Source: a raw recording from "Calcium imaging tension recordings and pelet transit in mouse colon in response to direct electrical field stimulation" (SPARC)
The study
The authors stimulate excised colons of adult mice electrically to determine effects on motility, using calcium imaging, tension recording and pellet transit. The colon was emptied and perfused with oxygenated Krebs-Ringer solution at 35 degrees.

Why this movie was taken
It is one of many recordings of the middle colon made while the proximal colon is stimulated (20 Hz, 10 s); others image cholinergic or nitrergic neurons. Here GCaMP6f is in Kit-positive interstitial cells of Cajal (ICC). Single widefield view, grey = GCaMP (brighter when calcium rises), 20x according to the file name, gamma 0.8. There are 479 frames, each the mean of 5 raw frames, covering about 120 s if 0.05 in the file name means seconds per raw frame (about 0.25 s per shown frame). Averaging may blur fast events. Scale is uncertain. Stimulus onset is not clearly given: "-10s_20Hz" in the name probably means duration and frequency. Movement, focus shifts and bleaching are not corrected, so brightness changes at a fixed place may not be calcium. One contrast for the whole movie. It was not chosen for what it shows and may be uneventful.

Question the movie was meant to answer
Does calcium signal in ICC of the middle colon, or movement of the tissue, change during the recording around stimulation of the proximal colon, and if so when and where?

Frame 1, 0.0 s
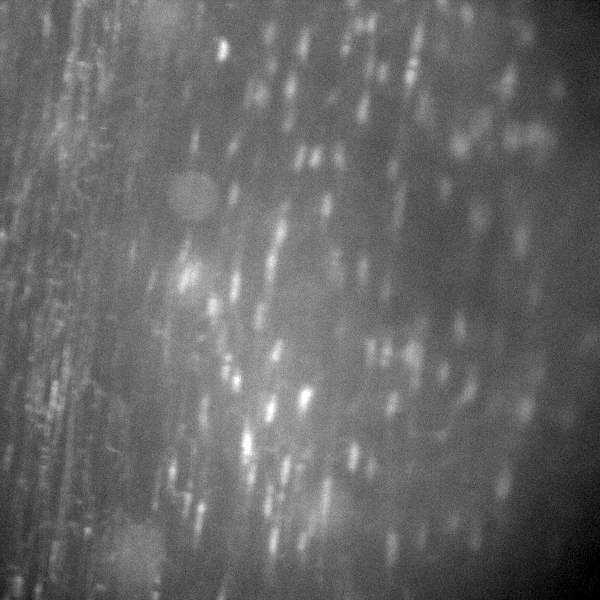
Interstitial cells of Cajal (ICC) sit between enteric nerves and smooth muscle in the colon wall. In other preparations, their calcium stores release calcium in brief bursts, which opens the chloride channel ANO1. The resulting depolarization spreads through gap junctions to the muscle and favours contraction. Known work also shows that acetylcholine generally increases this calcium activity, while nitric oxide suppresses it, for example in intramuscular ICC of the mouse proximal colon (PMC6416298). Stimulating the proximal colon therefore asks whether a signal travelling along the gut, through enteric neurons or through a propagating contraction, excites, quiets or simply drags the ICC of the middle colon.

Here, GCaMP6f marks many separate spindle-shaped bodies lying along a common axis, some drawn out into thin processes. Intramuscular ICC look like this, but pacemaker ICC also appear as separate spindles when only their bodies are bright, so one frame cannot settle the subtype. Along one flank, finer parallel strands and short branching threads are visible instead. Either the curved wall exposes another depth there, or these cells are at a different stage of activity. Bodies on the opposite side are blurred.

A few ICC are much brighter than their neighbours, and there is no field-wide flash. They may have high calcium now, but more GCaMP or better focus would look the same. A single frame cannot show whether the tissue is contracting, or whether stimulation has begun.

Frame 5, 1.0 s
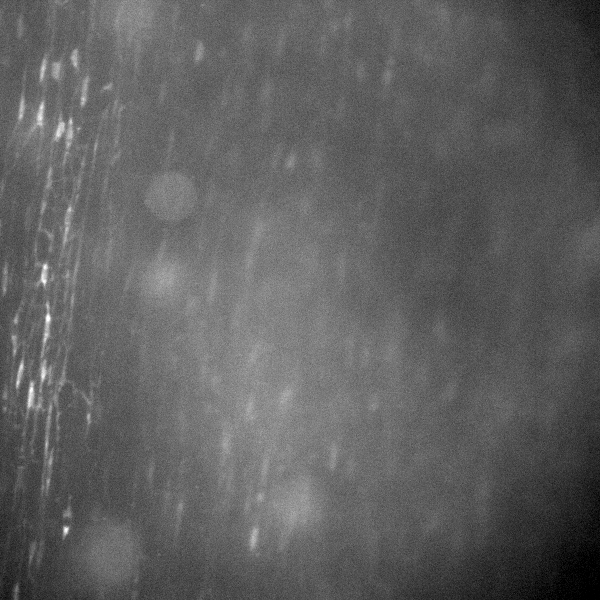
The ICC of the middle colon are probably losing calcium in order, as the tail of a burst of activity crosses the field. Spindle-shaped bodies on the side away from the meshed flank fade first, those in the middle follow, and by 1.0 s few remain visible there. The flank runs later: its fine threads give way to elongated bodies, which are brightest at about 0.75-1.0 s. Broad round structures nearby keep their size and brightness while the ICC fade, so loss of focus is unlikely to be the main cause. Recovery is expected after store release and calcium entry, as pumps and exchangers clear calcium, so this fading needs no inhibitory nerve input.

The wall also moves, carrying its ICC sideways across their long axis toward the meshed flank, and slows toward the end of the second. Recognisable ICC travel together with little change in spacing, so this looks more like bulk displacement than strong local shortening. Muscle contracting or relaxing nearby could pull the wall this way, as could passive settling in the bath. Without a known stimulus onset, none of these can be tied to stimulation.

The flank's long parallel processes and short branching links probably provide routes for electrical coupling, though contacts cannot be confirmed here. Less motion blur helps sharpen them, but their passage from threads to bodies suggests calcium changing within the cells.

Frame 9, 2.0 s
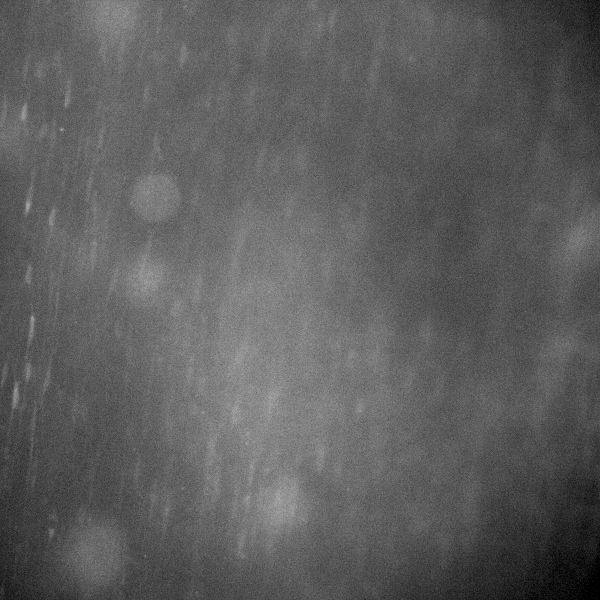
The ICC network finishes recovering and falls almost silent. The flank was the last part still active: its fine processes fade first, its bodies follow, and by 2.0 s only faint outlines remain across the field. Broad round structures stay visible at the same size throughout, so the cells have most likely lost their calcium signal rather than their focus. The order, with the middle dark before the flank, fits cells recovering in the sequence in which they were activated. A brief silence shared by all cells could be the ordinary rest after a burst, so it is not good evidence of nitrergic inhibition.

The wall slows but does not quite stop, then is carried sideways again toward the meshed flank, fastest around 1.5-1.8 s and slower by 2.0 s. Bodies on the flank and in the middle shift by similar amounts with little change in spacing along their long axis, so this still looks like bulk displacement rather than local shortening. The slowing and restart suggest an uneven pull, probably from muscle contracting or relaxing elsewhere, although bath or mounting movement could do the same. It happens while local ICC calcium is falling or low, so activity in these cells is not an obvious cause. No ICC in the field shows a clear calcium rise yet.

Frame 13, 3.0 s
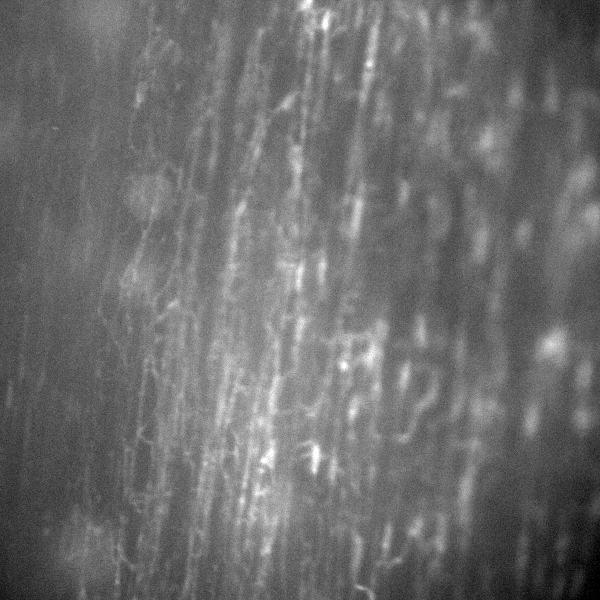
A calcium wave is sweeping through the ICC network, and cells that were nearly invisible light up in sequence. The rise starts by 2.3 s in bodies on the side away from the previously bright flank ICC. It then crosses the middle, perpendicular to the cells' long axes, and approaches cells near that flank by 3.0 s. Early cells stay bright as later ones join.

Branching processes and bodies brighten almost in place, already recognisable while faint. Nearby out-of-focus round bodies hardly change. Both argue against refocusing as the main cause. Sideways movement becomes clear only from about 2.8 s, after the first cells have lit, so local calcium activation precedes it, as expected if ICC depolarization helps trigger contraction.

The branching shows a connected network rather than isolated spindles, with spread by gap junctions or sequential nerve input. In mouse colon, both myenteric ICC and the ICC along the submucosal border of the circular muscle form pacemaker networks, and calcium transients propagate from cell to cell in the submucosal network (PMC7806270). Branching alone does not tell them apart. Whether stimulation evoked this wave is unknown.

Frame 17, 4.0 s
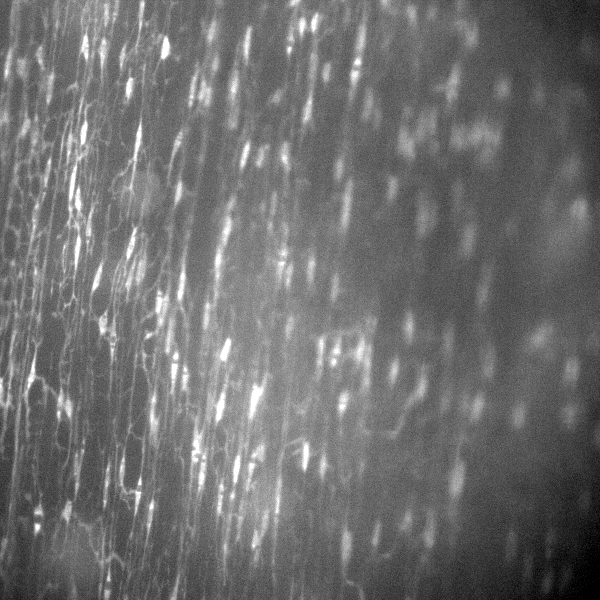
The calcium wave reaches the far flank, so the ICC network has now been activated right across the field. Cells nearest the middle appear first, at about 3.3 s. Spindle bodies and their branching processes follow by 3.5 s, and the outermost mesh by 3.8-4.0 s, after which little new lights up. From the first bodies to the outer mesh the crossing takes a little over 1 s. Threads are already thin when faint and then brighten almost in place, and the wall drifts only slightly toward this flank, so sideways entry of new cells cannot explain the sequence.

Behind the front, broad bright streaks in the middle give way to compact spindles. This is probably the same cells moving from activity in fine processes to activity in their bodies, helped a little by focus. On the opposite side bodies dim from about 3.3 s, as expected where cells were activated first and recover first. Round out-of-focus structures do not change size, which argues against a tilting wall as the main cause, and nothing here needs inhibition.

The exposed mesh shows an arrangement suited to spreading depolarization, in which each cell excites the next. It fits either myenteric or submucosal-border pacemaker ICC. No strong local contraction is evident, and a link to stimulation remains unproven.

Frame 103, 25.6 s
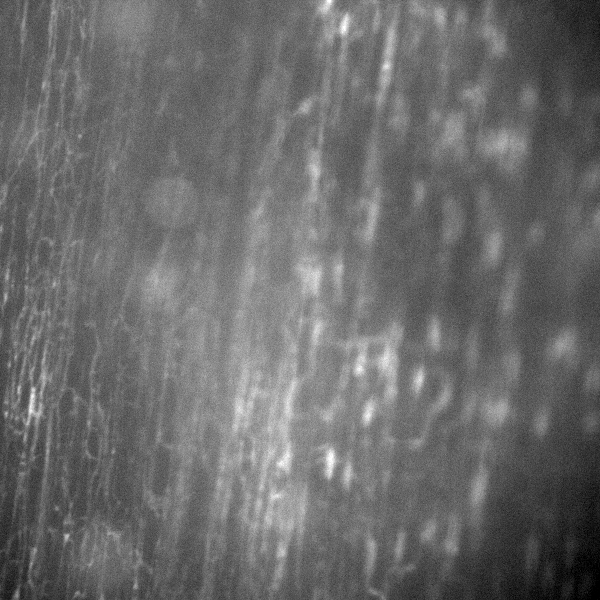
The ICC network is firing strictly rhythmic calcium waves, one every 4.5 s (peaks near 8.0, 12.6, 17.1 and 21.6 s), and falls almost silent between them. A given region stays lit for about 1.75 s. This is close to the submucosal-border ICC of mouse proximal colon, which fire about 15 times a minute with transients of about 1.8 s (PMC7806270). That makes this subtype a serious candidate, although myenteric ICC also pace the colon.

In the latest cycle, processes dim first. Bodies stay compact and sharply outlined for about another second as they fade, and most are undetectable by 24.1 s. A new wave appears on the side away from the meshed flank by 24.4 s and crosses the middle by 25.6 s. The outer mesh is also lit by then, ahead of some cells in between, so a second entry now feeds the field from the meshed flank. Fine threads light here before most bodies.

Blurred round structures keep their size throughout the silence, so focus cannot explain it. The wall slides toward the meshed flank from about 23.5 to 25 s, beginning before the local wave. Over these cycles its movement keeps no fixed timing with the calcium, so it is probably pulled from outside the field.

The spread probably reflects electrical coupling with voltage-driven calcium entry; in submucosal ICC, organised waves depend on L- and T-type calcium channels (PMC7806270). The brief silences look like recovery, not nitrergic inhibition, and no stimulus effect is identifiable.

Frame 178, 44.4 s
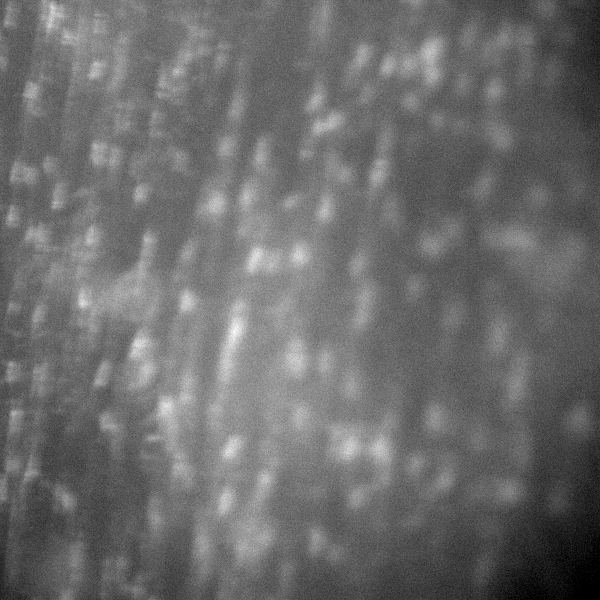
The ICC network keeps its 4.5 s rhythm until about 40 s, but the wall begins to move and then jerks hard. Waves peak on time near 30.6, 35.1 and 39.7 s. From about 33 to 36 s the wall changes depth, sharpening the middle and blurring the meshed flank. From about 37 to 41 s it slides toward that flank by nearly a fifth of the field, farther than any earlier slide.

Calcium then falls first on the side away from the meshed flank, and by 42.4 s nearly all cells are silent. The next wave appears at its usual entry side by 42.9 s and crosses most of the field by 43.4 s, with less delay between sides than before. The wall lurches from about 42.7-42.9 s, mainly along the cells' long axis, rebounds, and is then drawn away from the meshed flank. Recognisable clusters keep nearly the same spacing, so the pull probably comes from strong contraction nearby. Calcium and movement start too close together to say which leads. In submucosal ICC the lead over contraction is only about 0.18 s (PMC7806270), less than one frame here.

This timing points to stimulation. In companion recordings numbered the same way, middle-colon nitrergic and cholinergic neurons brighten from about 30-31 s on this clock, and the wall lurches at about 42 s. If the protocol was the same here, stimulation ran from about 30 to 40 s. It left the ICC rhythm almost unchanged while it lasted and was followed by a contraction soon after its end. A spontaneous contraction cannot be excluded.

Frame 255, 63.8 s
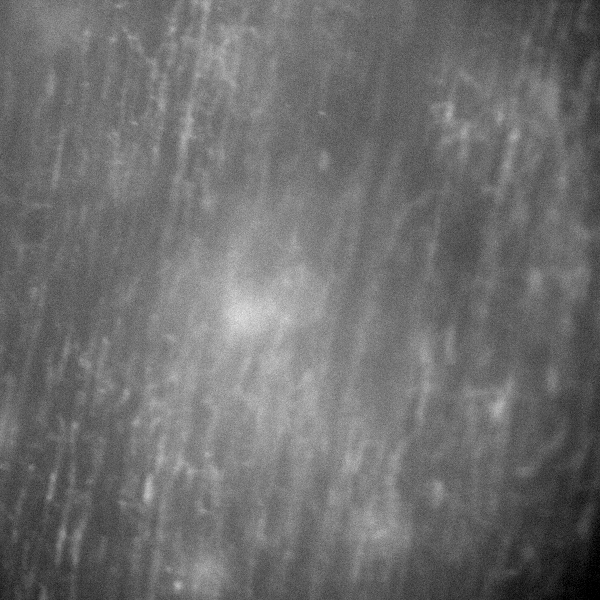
The ICC network keeps firing complete waves while the colon wall is dragged a long way, and its rhythm quickens. Wave peaks come near 48.5, 52.7, 57.0 and 60.8 s, so intervals shorten from 4.5-4.8 s to about 3.8 s. Threads and branching links still light first, within about half a second; bodies then dominate and fade last, and nearly all in-focus cells are quiet by 63.3 s. At 63.8 s the next wave is in its thread phase. Thin processes have a high surface-to-volume ratio, so calcium entry probably raises and clears their signal faster than in the bodies.

The wall was carried away from the meshed flank by more than half the field until about 57 s, then reversed and has been sliding back toward that flank since. Such travel needs sustained contraction or relaxation of neighbouring colon. Different cells now occupy each part of the view, so the side once called the meshed flank shows new tissue.

Wave entry has also changed. From 48.5 s the two sides light almost together, within about 0.5 s, instead of one leading by a second or more. The pacemaker site may have moved, nerves or stretch may excite many cells at once, or displacement may expose another part of the network. The glow between waves is higher from about 59 s, but it is diffuse and central, so tissue moving out of focus is as likely as raised calcium. These changes follow the jerk and could belong to a response, with no sign of inhibition.

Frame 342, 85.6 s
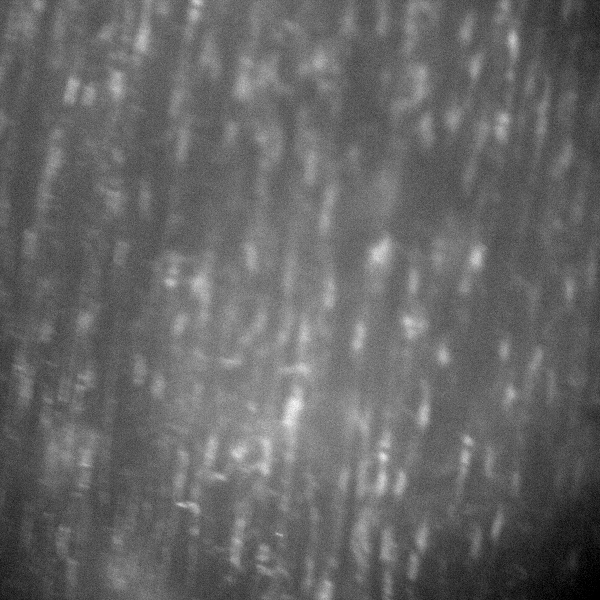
The ICC network loses its common rhythm and then regains it. Complete waves still peak at 64.5 and 68.3 s, but from about 68 to 84 s they shrink into small, overlapping rises. The field never falls silent: even at the quietest moments roughly a third to a half of the cells stay lit, where previously fewer than one in ten did. Neighbouring cells peak at different times, and many repeat every 2.5-3.3 s instead of about 4. This is faster but less coordinated firing, not inhibition. Nerve input or stretch may be exciting cells locally, or refractory patches may be breaking the wave. Sharp bodies and threads remain in view from about 78 s, so poor focus does not explain it.

One central spindle flares at 83.6 s while its neighbours fade, staying bright at 84.1 s, and another near the meshed side lights at 84.6 s. Such single-cell timing suggests local store release or private nerve input, which may be unmasked when the network is poorly synchronised.

The wall is carried toward the meshed flank by about half the field between 64 and 78 s, then stays displaced. Disorganisation spans both the travel and the stationary hold, so movement alone is not the cause.

Silence returns at 84.6 s. The next wave lights both flanks at 85.1 s and fills the field by 85.6 s, so the network is synchronous again. A brief back-and-forth twitch blurs bodies as it starts, far smaller than the lurch near 43 s; contraction or vibration could cause it.

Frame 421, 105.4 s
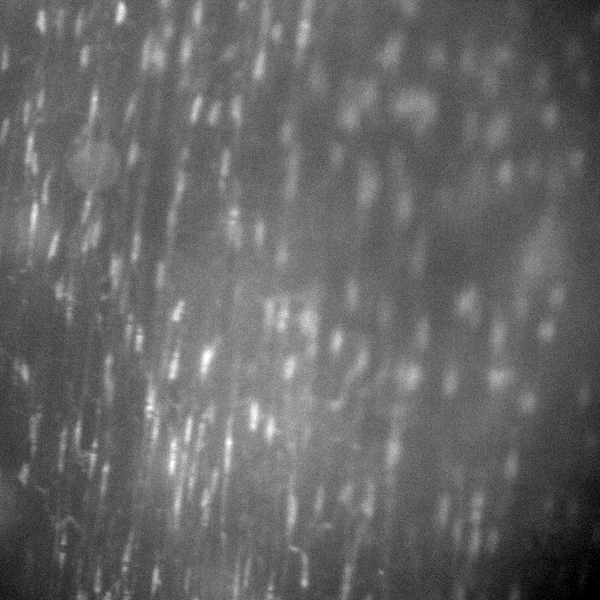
The ICC network of the middle colon has recovered full, synchronous calcium waves, and now fires faster than at the start. Peaks recur every 3.5-4.0 s across five cycles since 85.6 s, against 4.5 s in the first 35 s, so the quickening is sustained. Each cycle again ends in near silence. Waves mostly light both flanks first and the centre up to about 0.8 s later, as if two fronts converge.

Nearly all cells quiet by 102.9-103.4 s, though a few central spindles stay faintly lit, suggesting slower clearance or persistent local release. At 103.9 s, fine processes light on both flanks and toward the middle. Bodies join by 104.4 s and dominate by 105.4 s as threads fade. The wall hardly moves during this ignition, and a non-cycling round body stays visible and similar in size, so calcium rather than refocusing drives it.

Movement is now tied to the cycle better than in the early recording: the wall tends to slide away from the meshed flank a little over a second after calcium peaks, consistent with delayed muscle contraction or relaxation. Brief tugs toward the flank, strongest near 100-101 s, interrupt this. Overall the wall has recovered part of its displacement, moving away from the meshed flank by about a sixth of the field since 85.6 s. The faster rhythm could be an after-effect of earlier nerve activity or of stretch; warming or spontaneous drift would look the same.

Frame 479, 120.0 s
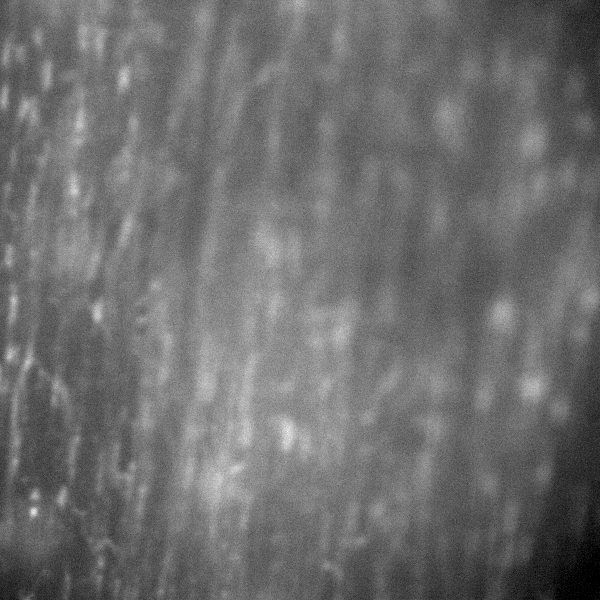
The ICC network ends the recording with full calcium cycles every 3.8-4.0 s, still quicker than the 4.5 s of the opening. Nearly matching thread-phase patterns at 116.0 and 120.0 s agree with this interval. The pace has eased only slightly from the 3.5-3.8 s just after waves resumed, so the network has not returned to its starting rate. The same branched threads light again, so the network reuses its routes. Bodies dominate by 117.0 s, and nearly all cells are quiet by 118.5 s.

The next wave starts faintly on the meshed flank at 119.0 s. Both flanks are lit by 119.5 s while the centre stays dark, and it fills by 120.0 s. In each of the last cycles the centre lags the flanks by about 0.5-0.8 s, as expected if activity converges from two sides. A round body remains visible through the silence, arguing against defocus.

The wall slides slowly toward the meshed flank as calcium falls, then reverses by 119.5 s as the flanks ignite. This timing suggests a mechanical cycle coupled to ICC activity, though not which drives which. Landmarks are now close to their places in the first seconds, so the wall has recovered its position before the network has recovered its rate.

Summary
ICC in the middle colon work here as a coupled pacemaker network that repeatedly raises calcium, recovers and fires again. Waves came every 4.5 s for the first 40 s, quickened to about 3.8 s by 57-68 s, broke up from about 68 to 84 s, and then resumed every 3.5-4.0 s to the end. In each organised cycle, fine branching processes light first, bodies then dominate, and most cells fall nearly silent. The spindle-only view at 0.0 s was the late phase of a wave. Rate and duration (about 1.75 s per region) resemble submucosal-border ICC of mouse proximal colon (about 15 per minute, about 1.8 s; PMC7806270), but myenteric ICC are not excluded.

Waves first entered from the side away from the meshed flank, taking about 1-1.7 s to cross. A second entry on the meshed flank was present by 25.6 s. From about 48 s both sides lit nearly together, and in most waves after 89 s the centre lit last. The wall moved little until about 37 s, slid toward the meshed flank, jerked near 42.9 s, then travelled more than half the field away from that flank by 57 s and back past its starting place by 78 s. It had largely returned by 108 s.

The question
Yes, both changed. Movement changed first: a shift in depth near 33-36 s, a slide from 37 s, the jerk at 42.7-42.9 s, and the large excursion until about 108 s. Calcium changed later: quicker waves from about 57 s, loss of synchrony across the field from 68 to 84 s with a third to a half of cells lit at the quietest moments, then a return of full waves at a faster rate. There is no sustained inhibition.

Stimulation is the probable cause. This file has no marker, but in three companion neuron recordings with the same numbering, neurons brighten at about frames 121-125 (30-31 s here), and the wall lurches at about frames 167-172 (42-43 s here). A second ICC recording shows the same order: regular waves, a lurch near frame 166-168, small disorganised waves until about frame 255, then recovery. If the protocol was shared, stimulation ran from about 30 to 40 s. It hardly altered ICC timing while on, and the main contraction and calcium changes followed its end. No unstimulated recording was compared, so spontaneous activity is not fully excluded.

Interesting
1. The network lost synchrony without going quiet. Between 68 and 84 s many cells fired every 2.5-3.3 s, out of step. Lingering excitatory nerve input or stretch may raise excitability unevenly, or impaired coupling may split the network. Single spindles flaring at 83.6 and 84.6 s fit this. The loss of shared silence is fairly certain; the mechanism is a guess. Test with tetrodotoxin, atropine and nitric oxide synthase inhibition, then with the colon held at fixed length and with gap junction blockers.

2. The ICC rhythm persisted almost unchanged during the probable stimulus, and the strong movement came after it. Nitrergic neurons brighten during stimulation in a companion recording, so inhibition may hold the muscle back until rebound, while pacemaker ICC escape it. Confidence is low. Test with a recorded stimulus marker, L-NNA, and simultaneous muscle and ICC calcium imaging.

3. Processes fire and clear before bodies. Calcium may enter thin processes through voltage-gated channels, with slower store release or clearance in bodies. Submucosal ICC need both L- and T-type channels for organised waves (PMC7806270). The order is fairly certain, the mechanism open; a different cell type overlying the bodies is possible. Test with faster, motion-corrected imaging, membrane-labelled Kit cells, and channel blockers.

